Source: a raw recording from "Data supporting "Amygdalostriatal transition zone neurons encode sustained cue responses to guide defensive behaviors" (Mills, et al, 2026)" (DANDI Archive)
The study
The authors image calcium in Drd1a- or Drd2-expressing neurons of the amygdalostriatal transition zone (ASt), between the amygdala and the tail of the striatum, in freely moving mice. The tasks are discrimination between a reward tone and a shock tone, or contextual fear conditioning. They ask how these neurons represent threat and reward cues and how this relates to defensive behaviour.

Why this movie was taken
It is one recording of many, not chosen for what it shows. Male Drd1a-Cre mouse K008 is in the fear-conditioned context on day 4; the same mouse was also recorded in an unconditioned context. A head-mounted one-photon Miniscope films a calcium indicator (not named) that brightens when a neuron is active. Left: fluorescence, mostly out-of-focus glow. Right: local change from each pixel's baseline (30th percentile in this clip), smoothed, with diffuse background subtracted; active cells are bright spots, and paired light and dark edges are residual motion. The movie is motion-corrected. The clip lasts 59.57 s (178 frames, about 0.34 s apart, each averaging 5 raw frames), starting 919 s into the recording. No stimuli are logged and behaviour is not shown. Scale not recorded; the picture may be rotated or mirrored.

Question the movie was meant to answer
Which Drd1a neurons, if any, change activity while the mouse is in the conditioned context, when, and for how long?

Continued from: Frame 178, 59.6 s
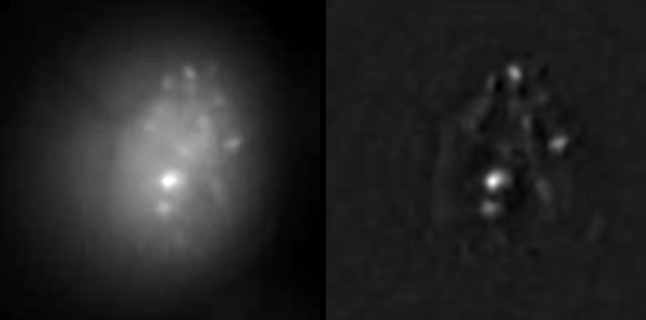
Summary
Drd1a neurons of the amygdalostriatal transition zone probably resemble striatal spiny neurons, which rest hyperpolarized and fire when convergent input depolarizes them. Spikes admit calcium quickly and clearance is slower, so each bout rises fast and fades gradually.

At 0.0 s one marginal cell was already active and the rest were quiet. Until about 18 s cells mostly fired in turn, briefly. From 18.2 s an original-end cell stayed raised for some 15 s, while others joined it around 24–28 s. The neuron brightest in raw fluorescence fired strongly from 32.3 s, peaking near 33.7 s. Staggered recruitment followed, including a close pair near 36 s and an intense bout in another end neuron from 42.7 s, strongest near 44 s. Near 47 s a neuron overlapping the brightest cell fired; the brightest cell itself fired again near 53 s, and their merged signal was still raised at the end. Another original-end neuron rose from about 49 s. Two more neurons were rising at 59.2–59.6 s. Several cells fired two to five times.

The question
Partly. About 20 Drd1a sources change activity in the conditioned context, at staggered times, in roughly 40 bouts. Most last a few seconds. The exceptions are the original-end cell (18.2 to about 34 s), the end neuron (strong at 43.4 s, faint by 49.8 s), the other original-end neuron (about 49 s to the end), and the brightest neuron and its overlapping neighbour (the former from 32.3 s for over 7 s, the two together from about 47 s to the end). Slow calcium clearance means firing was probably shorter than these signals. Tissue motion obscures weak events, and the clip-based baseline could hide steadily active cells. A clip of the same mouse in the unconditioned context shows similarly staggered bouts, some over 10 s, so nothing here shows that context or threat caused the activity; one clip each cannot compare their rates.

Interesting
1. Signal duration differs widely between neurons but repeats within a neuron. Decay time constants run from about 1.5 s to 10 s, yet one cell gave 2.6–3.2 s over three bouts and another 4.3–5.1 s over three. The original-end cell's 15 s signal follows a single 5 s decay. Cell-specific calcium handling or indicator level could therefore explain much of the difference, without persistent input. Confidence is moderate. Spike recordings with calcium imaging in slices would test it.

2. Distant cells sometimes rose nearly together, around 18–19, 36 and 59 s, but such pairs are no more common than expected: 13 pairs of onsets within one frame, against about 13 when each cell's timing is shifted independently. Shared input is not needed to explain them. In striatum, co-activity is greater among nearby neurons (PMC12844889), so a weak effect could be missed in one minute. Confidence is moderate. Test the full session, aligned to video or accelerometry.

3. A thin process brightened below the brightest soma near 33.3 s and again near 53.2 s, and not while only its overlapping neighbour climbed; both times it faded sooner than the soma. Back-propagating spikes may load this cell's dendrite. Confidence is moderate that it belongs to this cell, low that it is a dendrite. Two-photon imaging of sparsely labelled cells would establish continuity and timing.

